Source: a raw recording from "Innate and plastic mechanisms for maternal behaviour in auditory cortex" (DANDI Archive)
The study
The authors image calcium in excitatory or inhibitory neurons of the auditory cortex of female mice during pure tones, recorded pup distress calls, and calls morphed faster or slower. They ask how much of the cortex's sensitivity to pup calls is innate, and how experience with pups and oxytocin shape it.

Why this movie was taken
It is a baseline recording from a pup-naive virgin C57BL/6 female, before co-housing with a mother and litter. Pure tones in half-octave steps were played; sound times are not stored. In vivo two-photon imaging of a calcium indicator (type not recorded) in excitatory neurons; a cell brightens as calcium rises with firing. One grey panel, about 0.256 s per frame, 0 to 59.14 s on the clip's clock, from raw frames 1184-1417 of 1450, so late in the recording. Scale and imaging depth are not recorded. A running mean of 3 frames (0.8 s) blurs fast changes; light smoothing, fixed contrast, gamma 0.7, enlarged 1.5-fold. Motion and bleaching are not corrected, so shifts of the whole picture can mimic brightness changes. The picture may be rotated or mirrored.

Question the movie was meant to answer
Which excitatory cells, if any, change in brightness while tones are played to a naive female, and when?

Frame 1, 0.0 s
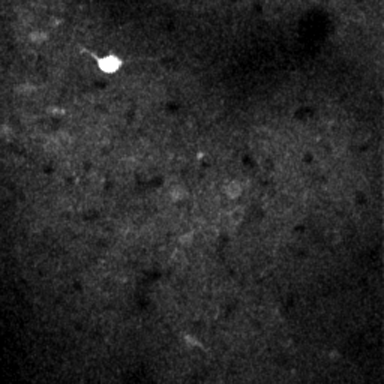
Excitatory neurons of the auditory cortex turn sound into spikes here: tones reach them through thalamic and cortical synapses, depolarisation opens voltage-gated calcium channels, and the calcium indicator brightens with firing. In other work, such signals rise within a fraction of a second and decay over about a second as calcium is pumped out, while local inhibition keeps many cells quiet. In this pup-naive female, the recording asks which cells tones recruit before maternal experience could reshape the circuit.

For now the population looks mostly quiet, although one frame cannot separate resting calcium from indicator level. A few somata stand just above a diffuse haze, probably neuropil: dendrites and axons too fine to resolve. Dark gaps are probably vessels in cross-section, the large round one especially, and smaller unlabelled cell bodies. One neuron is the exception: its soma saturates the display and a process, probably a dendrite, leaves it within the focal plane. Its signal fills the cell with no dark nucleus visible, so it may be overfilled with indicator or chronically calcium-loaded rather than responding to a tone; clipping would hide a dark nucleus and further rises in its soma, so its unsaturated process and the dim cells are the more informative places to watch.

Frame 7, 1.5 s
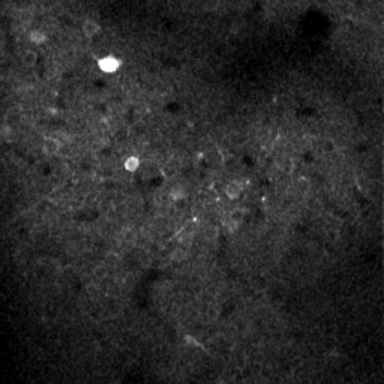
One excitatory neuron near the middle of the field probably fires a burst, loading its cytoplasm with calcium through voltage-gated channels. Barely above the neuropil until 0.8 s, its soma emerges by 1.0 s and is still brightening at 1.5 s, as a ring around a dim nucleus. That pattern fits indicator kept out of the nucleus, unlike the filled, saturated cell. The frame averaging blurs the true onset, and with no sound times a tone response cannot be told from spontaneous firing.

Scattered puncta and a thin process also appear, possibly active dendrites, spines or axonal boutons. However, the saturated neuron's process fades while faint ring-shaped somata and different dark gaps appear elsewhere, so the tissue probably moved slightly in depth. That could explain many of the fine structures and part of the neuron's rise; its decay while its neighbours stay in focus would favour firing. The saturated cell's process is therefore a less reliable calcium readout than I suggested.

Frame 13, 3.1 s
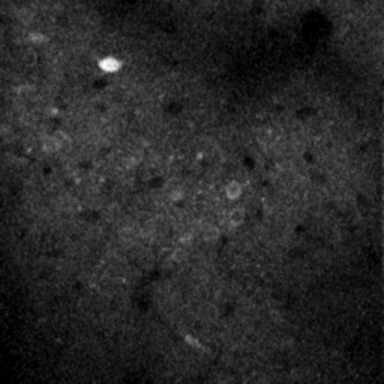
The ring-shaped neuron clears its calcium load, which makes a burst of firing the likelier cause of its rise. Its soma dims steadily from 1.5 s, falling most by about 2.3 s, while its outline stays sharp and the nearby soma and vessel-like gaps stay in focus. The signal falls with a time constant of about 0.7 s, slightly stretched by frame averaging, probably as pumps and exchangers remove the calcium. Its nucleus, darkest at onset, approaches the brightness of the cytoplasm by 2.0 to 2.3 s, as if nuclear calcium lagged. One bright punctum near the centre fades over the same period, so it may be a briefly active bouton or dendritic segment.

The saturated neuron is probably unloading too. Its process is gone by about 2 s and its soma falls mostly below clipping by 3.1 s; in visual cortex, dendritic calcium signals also decay faster than somatic ones (PMC6974354). Its nucleus still looks filled, which cannot separate indicator in the nucleus from nuclear calcium. From about 2.8 s the tissue probably shifts in depth again, because many fine puncta fade together while a ring-shaped soma to one side sharpens. The active neuron's final disappearance is therefore partly ambiguous.

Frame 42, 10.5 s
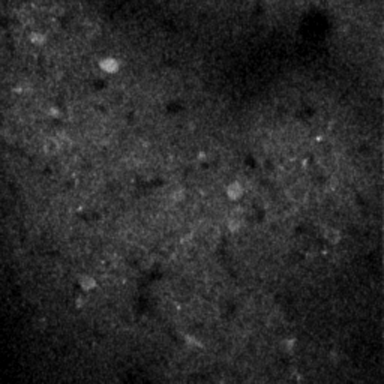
Individual excitatory neurons fire at separate moments rather than as a population. The neuron that burst at 1.5 s returns as a weaker ring at 4.6 s, just as the brightest neuron reloads and regains its process. By 5.1 to 5.6 s a neuron in a previously dark area shows a calcium-loaded soma ringing a dim nucleus, with several dendrites around it; spikes that spread back could open calcium channels there too. It fades by 6.7 s while its neighbours stay in focus, so a brief burst is likely. A process at the field's edge rises with it but stays bright to 7.9 s, and two separate puncta flare at about 7 s. A second ring-shaped neuron, faint since 3.1 s, peaks near 8.2 s, and a smaller one beside it follows briefly at 9.2 to 9.7 s. Such staggered activity could reflect different tone preferences or spontaneous firing.

The brightest neuron dims strongly by 10.5 s, so chronic calcium loading fits less well than I suggested. The second ring neuron's nucleus, about half as bright as its cytoplasm at its peak, matches it by 10.0 s. Nuclear calcium may lag there, but steady cells also dim at 10.0 to 10.5 s, so a depth shift probably contributes.

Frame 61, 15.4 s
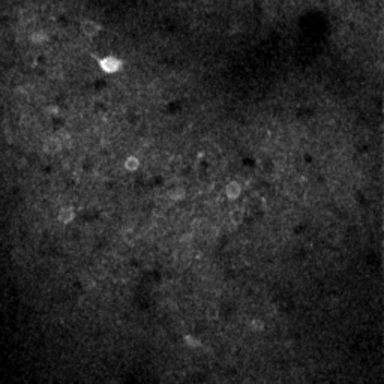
Single excitatory neurons keep firing in separate bursts, and the neuron that burst at 1.5 s and weakly at 4.6 s probably fires twice more. Its soma loads faintly at 12.8 to 13.1 s, is lost in the neuropil by 13.8 s, and returns brighter at 15.4 s as a crisp ring around a dark nucleus. The nearby dark gaps persist, so firing explains this better than movement alone. Other somata join at different times: one toward the field's edge appears by 14.6 s and is still visible at 15.4 s, while another fades after 12.8 s. The two puncta that flared near 7 s flare together again at about 11 s and decay by 12.8 s, perhaps as parts of one axon or dendrite. Over 11.5 to 12.3 s the lower soma that fired at 5.6 s brightens too, with a compact body beside it.

The brightest neuron jumps to saturation by 11.3 s, declines until 14.6 s, then rises again. This resembles repeated bursts with slow calcium clearance, although its process and many puncta sharpen together at 11.3 to 12.0 s, so a depth shift may contribute. At the start of both rises, 11.0 and 15.4 s, its rim gains on its centre, weakening my claim of a nucleus filled with indicator.

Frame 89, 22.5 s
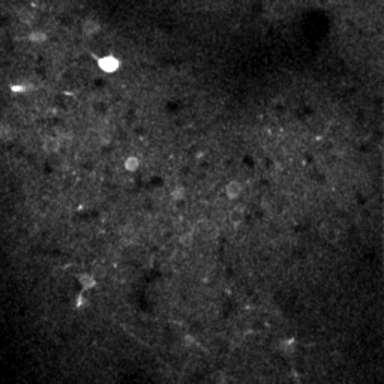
Two excitatory neurons become active almost together, twice. The repeatedly bursting ring neuron and the brightest neuron both peak at 15.9 s, and a soma beside the brightest one rises with them. The ring neuron then fades into the neuropil by 17.7 s with a time constant of about 0.7 s, while the brightest dims for about four seconds with one near 3 s, probably because it keeps firing or clears a larger load. By 21.2 s all three are bright again, the brightest saturated with a long dendrite lit. Neighbouring faint somata and dark gaps persist, so probable bursts explain this better than movement alone. My picture of separate firing was therefore too strict: a tone, shared spontaneous input or arousal could recruit them. One punctum flares alone around 17.7 s, perhaps an active bouton or dendritic segment.

From 22.0 s activity reaches another set, much of it seen before: the lower soma and the compact body beside it, the process at the field's edge, and the two puncta that flared near 7 and 11 s. This recurrence favours real activity, though a small depth shift may contribute to the thin fibres. The ring neuron has dimmed and its nucleus filled in, as at 16.6 s, perhaps through delayed nuclear calcium or slight defocus.

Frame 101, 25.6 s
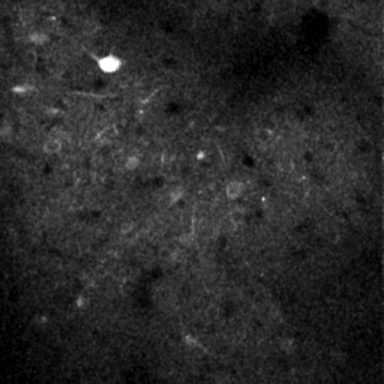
The twice-paired ring neuron probably fires again, this time without a clear partner. Its calcium falls close to neuropil level by 23.6 s, then reloads to a crisp, bright ring at 24.6 s and fades by 25.6 s, while neighbouring somata and dark gaps persist. Such quick clearance and reloading favours a discrete new burst over movement. The nucleus again fills in as the cytoplasm dims, while a central ring neuron keeps its dark nucleus at 25.6 s, which makes delayed nuclear calcium more plausible than defocus. The brightest neuron stays partly saturated, so I cannot tell whether it joined at 24.6 s, although it rises slightly at 25.6 s. The soma beside it brightens only weakly. The shared drive I proposed gains little support here.

The structures active at 22.5 s unload at different rates. The lower soma fades first, while the compact body beside it, the process at the field's edge and a nearby punctum remain bright until about 23.6 s. The compact body's separate time course suggests another cell or process rather than that soma's dendrite. At 25.6 s thin fibres appear together in several places, which could be axonal or dendritic activity, but a small depth shift is at least as likely.

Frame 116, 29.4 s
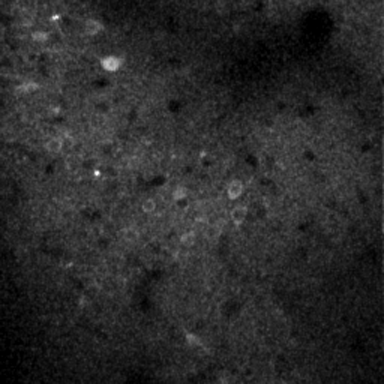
The brightest neuron probably clears a large calcium load as its firing subsides. Its soma, still partly saturated at 26.9 s, dims steadily to 29.4 s while its centre stays at least as bright as its rim, as in its earlier declines. Such filling belongs to the unloading phase in this cell, whereas its rim gained on the centre when it reloaded, which fits nuclear calcium that lags the cytoplasm better than fixed overfilling. Its process and the thin fibres vanish between 26.1 and 26.9 s, more like a depth shift than simultaneous silencing, so those fibres were poor evidence of activity. The picture also slides slightly near 28 s and does not return, so a changed plane may add to the decline.

Meanwhile a central ring neuron, the one that fired at 8.2 s, brightens modestly from 26.9 to 28.4 s. Its nucleus fills from the start, unlike at its earlier burst, so a depth shift may contribute. Another soma near the brightest cell rises by 28.2 to 28.7 s and then weakens, suggesting a separate burst. A punctum appears at 28.7 s and brightens by 29.4 s at the site that flared at 17.7 s. Recurrence there favours an active bouton or dendritic segment over a new focal plane.

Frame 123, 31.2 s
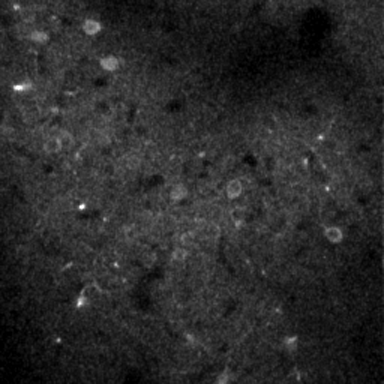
Activity passes from one small set of neurons to another, and by 30.7 s it probably spreads into many processes. The small ring neuron beside the central group that fired at 9.5 s peaks at 29.7 to 30.0 s and has largely faded by 30.7 s. The soma beside the formerly brightest cell loads with calcium from 30.0 s, outshines it by 30.7 s and then starts to dim, while its neighbour keeps clearing calcium. The punctum that was bright at 29.4 s decays by 30.2 s while nearby somata and dark gaps persist, as expected of a briefly active bouton or dendritic segment.

From 30.7 s, a neuron in a previously dim area emerges, a crisp ring by 31.2 s, with a beaded line of puncta nearby, perhaps its dendrite. Much of the set that lit at 22.5 s returns with it: the edge process from 31.0 s, the paired puncta, and the compact lower body, now with a curved process while the soma beside it stays dim. The same set returning favours shared drive over chance, though the sharpening of other faint rings suggests that a small depth shift contributes.

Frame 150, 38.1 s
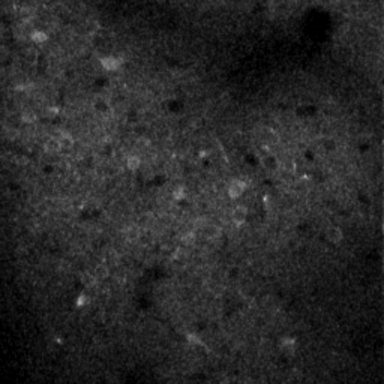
Several excitatory neurons probably fire in quick succession, then the group quiets. Between 32.3 and 33.5 s a neuron below the central group loads with enough calcium to saturate a little of its cytoplasm and light a thin process, probably a dendrite. The lower soma beside the compact body brightens with it. Both have faded strongly by 34.8 s while nearby gaps persist, fitting brief bursts and calcium extrusion. By then the small ring neuron of 30.0 s is bright again, peaking at 35.1 s. At 35.6 s the repeatedly active ring neuron and the formerly brightest one flare together, as they did at 15.9 and 21.2 s, which supports shared drive. The ring neuron then fires without that partner at 37.6 s. The compact lower body stays active through several peaks, the largest at 36.9 s.

The ring neuron that emerged at 31.2 s peaks near 33.0 s, then unloads slowly, nearly vanishing by 38.1 s. Its nucleus fills at 33.5 s and reopens by 35.8 s; so does a central neighbour's, although that cell's cytoplasm hardly changes, favouring depth shifts over delayed nuclear calcium here. Another shift probably explains some fading puncta and new fibres at 38.1 s.

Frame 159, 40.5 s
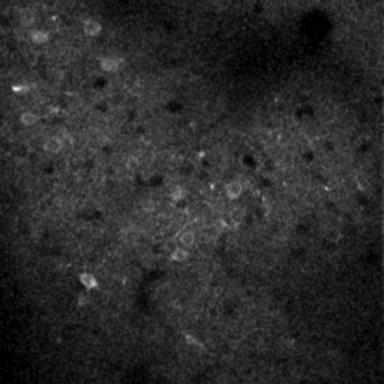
Previously active excitatory neurons probably fire again after the lull, one or two at a time. The lower soma that fired at 5.6, 22.5 and 33.5 s, near rest at 38.4 s, loads with calcium by 38.9 s and brightens further by 39.4 s, with short processes at its corners. It dims slightly by 39.9 s, then brightens again by 40.5 s, perhaps through a second burst before the first load cleared. The compact body beside it fades over the same period, which again suggests that the two are separate. The small ring neuron beside the central group, last bright at 35.1 s, reappears at 39.9 to 40.2 s and weakens by 40.5 s, fitting a briefer burst.

From 40.2 to 40.5 s, the process at the field's edge starts to flare again while a thin central process and nearby somata brighten, including the neuron that saturated at 33.5 s. Shared input could recruit them. However, several faint rings emerge elsewhere, and central nuclei had already opened from 39.4 s, so depth shifts probably contribute.

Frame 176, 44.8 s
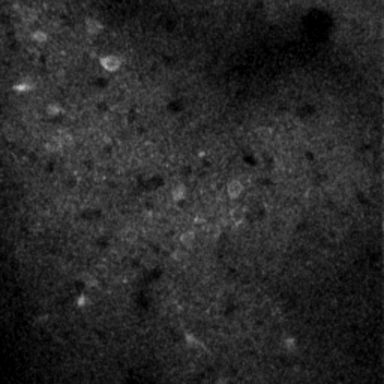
Excitatory neurons probably hand activity from cell to cell again. The edge process reaches its peak at 41.5 s and then wanes slowly. The lower soma stays loaded at 41.2 s, then loses most of its calcium signal by 42.0 s. The compact body beside it reloads from 41.2 s, lights a short process by 42.5 to 43.3 s, and then dims. A neuron near the lower edge, which had brightened with it at 22.5 and 31.2 s, follows a similar course, peaking near 43.0 s with a process lit, so the two probably share drive. The punctum that flared at 17.7 and 29.2 s flares again around 42.5 s, still without a visible parent soma. In the upper group, one soma brightens at 44.0 s and fades as the formerly brightest cell beside it becomes a bright ring around a dark nucleus at 44.8 s. Local excitation could link them, but chance could too.

At 44.0 s the thin central process, adjacent ring and a nearby punctum reappear together, much as at 40.5 s, so that process was probably revealed by focus rather than by the shared input I suggested. The lower soma stays faint despite this similar view, favouring real calcium clearance there.

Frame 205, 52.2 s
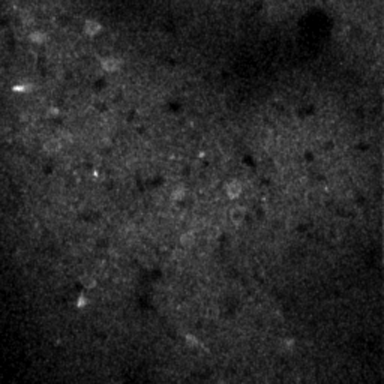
The upper neuron fires briefly and then winds down in two steps. Its cytoplasm peaks around a dim nucleus at 45.1 to 45.6 s and loses about two thirds of its rise by 46.8 s, while its nucleus fills in and a central ring neuron's does not. That order suggests that nuclear calcium follows the cytoplasm. A smaller rebound at 47.4 to 47.6 s, probably further spikes, fades to a faint ring by about 49.4 s while the dark gap beside it persists. Its neighbouring soma fires at other moments, near 46.6 s and more strongly at 51.5 s, so the two are not simply linked. The central ring neurons barely change, so no population-wide response is evident.

The edge process and the compact lower body both reach a low near 48.9 s, then peak together at 50.2 s. Both dip again near 51.2 s and recover, but the edge process now outgrows its first peak while the body does not. Their shared timing could be common input or a depth shift; their unequal second peaks favour activity. Puncta beside the central group appear together at 50.9 s and mostly vanish by 52.2 s, so focus or shared input could explain them. The punctum of 17.7, 29.2 and 42.5 s starts its fourth flare at 52.2 s.

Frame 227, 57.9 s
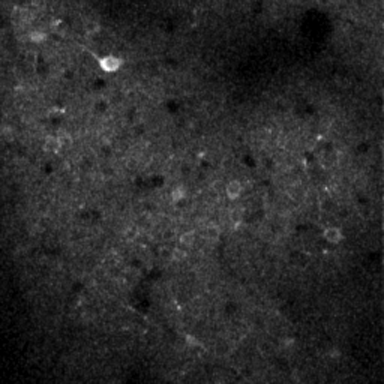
An upper excitatory neuron that had been close to rest probably fires a strong burst at the end of this interval. Its soma stays a faint ring until 56.1 s, brightens slightly with a process emerging by 56.8 s, then reaches saturation along its rim by 57.9 s around a dimmer nucleus, with a long dendrite lit. Its outline and the dark gap beneath it stay in place, and central ring neurons barely brighten, so calcium entry explains this far better than movement. Spikes spreading back into the dendrite could load it too.

Earlier activity unwinds one cell at a time. The edge process dims sharply by 53.3 s and the recurring punctum disappears by 54.0 s, supporting brief activity in both. An elongated neuron near the lower edge, visible but steady until now and different from the one that peaked at 43.0 s, flares with its process at 53.3 to 54.0 s and has largely cleared by 55.0 s. The paired puncta flare at 54.8 s, and the small ring neuron beside the central group fires once more near 55.4 s.

At 57.9 s the ring neuron that fired at 31 to 34 s and several puncta reappear on the opposite side. Shared drive is possible, but fine fibres emerging elsewhere suggest that a depth shift contributes.

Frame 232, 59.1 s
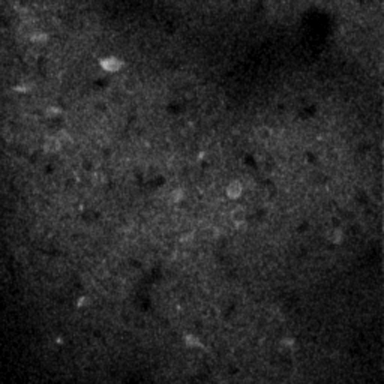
The strongly firing upper neuron starts to unload its calcium. A few pixels of its soma stay saturated until about 58.1 to 58.4 s, then it dims steadily but remains well above its earlier faint ring at 59.1 s, as expected if extrusion needs more than a second after a large load. Its dendrite shortens from view and its nucleus fills in from 58.4 to 58.6 s. The same order followed its burst near 45 s, so nuclear calcium probably lags the cytoplasm. A central ring neuron's nucleus fills without that cell dimming by 59.1 s, and nearby dark gaps change, so a depth shift probably adds to the last frames.

The ring neuron on the opposite side brightens until 58.1 to 58.4 s, with a thin process and puncta beside it, then fades almost to neuropil level. Because it rises before the shift, a burst slightly later than the upper neuron's is plausible, though defocus may hasten its loss. The edge process, the compact lower body and several of the recurring puncta peak with it around 58.4 s, so part of the set seen at 22.5 and 31.2 s may be recruited again. Central somata show no matching surge, so the clip ends with activity in a small subset that cannot be assigned to tones.

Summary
Excitatory neurons of the auditory cortex turn synaptic drive into spikes. Spikes open calcium channels, and extrusion then dims the indicator, here with time constants near 0.7 to 1 s in briefly firing cells and about 3 s or more in the early, large loads of the brightest one. Activity is sparse and staggered, and much of it comes from the same few cells. One ring neuron bursts at 1.5, 15.9, 21.2 and 24.6 s, more weakly at 4.6, 13.1, 35.6 and 37.6 s, and not clearly afterwards. A small ring neuron beside the central group fires at 9.5, 30.0, 35.1, 40.2 and 55.6 s. A lower set (a compact body, a neuron near the lower edge and several puncta, often with an edge process) lights together near 23 and 31 s, and partly near 11, 43 and 58 s.

The neuron saturated at 0.0 s reloads near 4.9, 11.5, 15.9, 21.2, 35.6, 45.1 and 57.9 s. As it reloads its rim gains on its centre, and the nucleus fills as the soma dims, so delayed nuclear calcium fits better than my early idea of fixed overfilling. Depth shifts also change nuclei, puncta and processes together, as at 33.5 s, and the view slides slightly near 28 s without returning.

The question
Partly. The movie shows which cells change and when, but not whether tones cause it, because sound times are missing. The clearest cases are the brightest neuron and the repeatedly bursting ring neuron. Some central somata stay visible throughout with little change, and I saw no population-wide surge. Tone responses, spontaneous firing and arousal all remain possible. In other work, repeats of one tone recruit different sparse ensembles (PMC12685297), so assigning tuning would need many timed trials.

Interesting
1. The brightest neuron and the repeatedly bursting ring neuron peak within about 0.3 s of each other at 4.6 to 4.9, 15.9, 21.2 and 35.6 s, yet each also fires without a clear partner. Their faster changes correlate (about 0.4, above time-shifted controls), but more weakly after 28 s and not in another recording of this field during pup calls, where the ring neuron was barely active. Flexible shared input is possible. Motion-corrected trials with tone and pupil records would test it.

2. The compact lower body and the neuron near the lower edge rise and fall together (correlation 0.8), here and in that other recording. Common input or a direct connection could do this, with shared movement as the main rival. Stimulating one cell while recording the other would separate them.

3. One punctum flares at 17.7, 29.2, 42.5 and 52.7 s, each time at the same place and without a visible parent soma. Two others flare together near 7, 11, 23, 31 and 55 s, probably as parts of one neurite. They could be boutons or dendritic segments. Confidence is moderate: shifts of a few micrometres change the brightness of boutons far more than that of somata (PMC7318612). Fast volumetric imaging with a calcium-independent label would settle it.

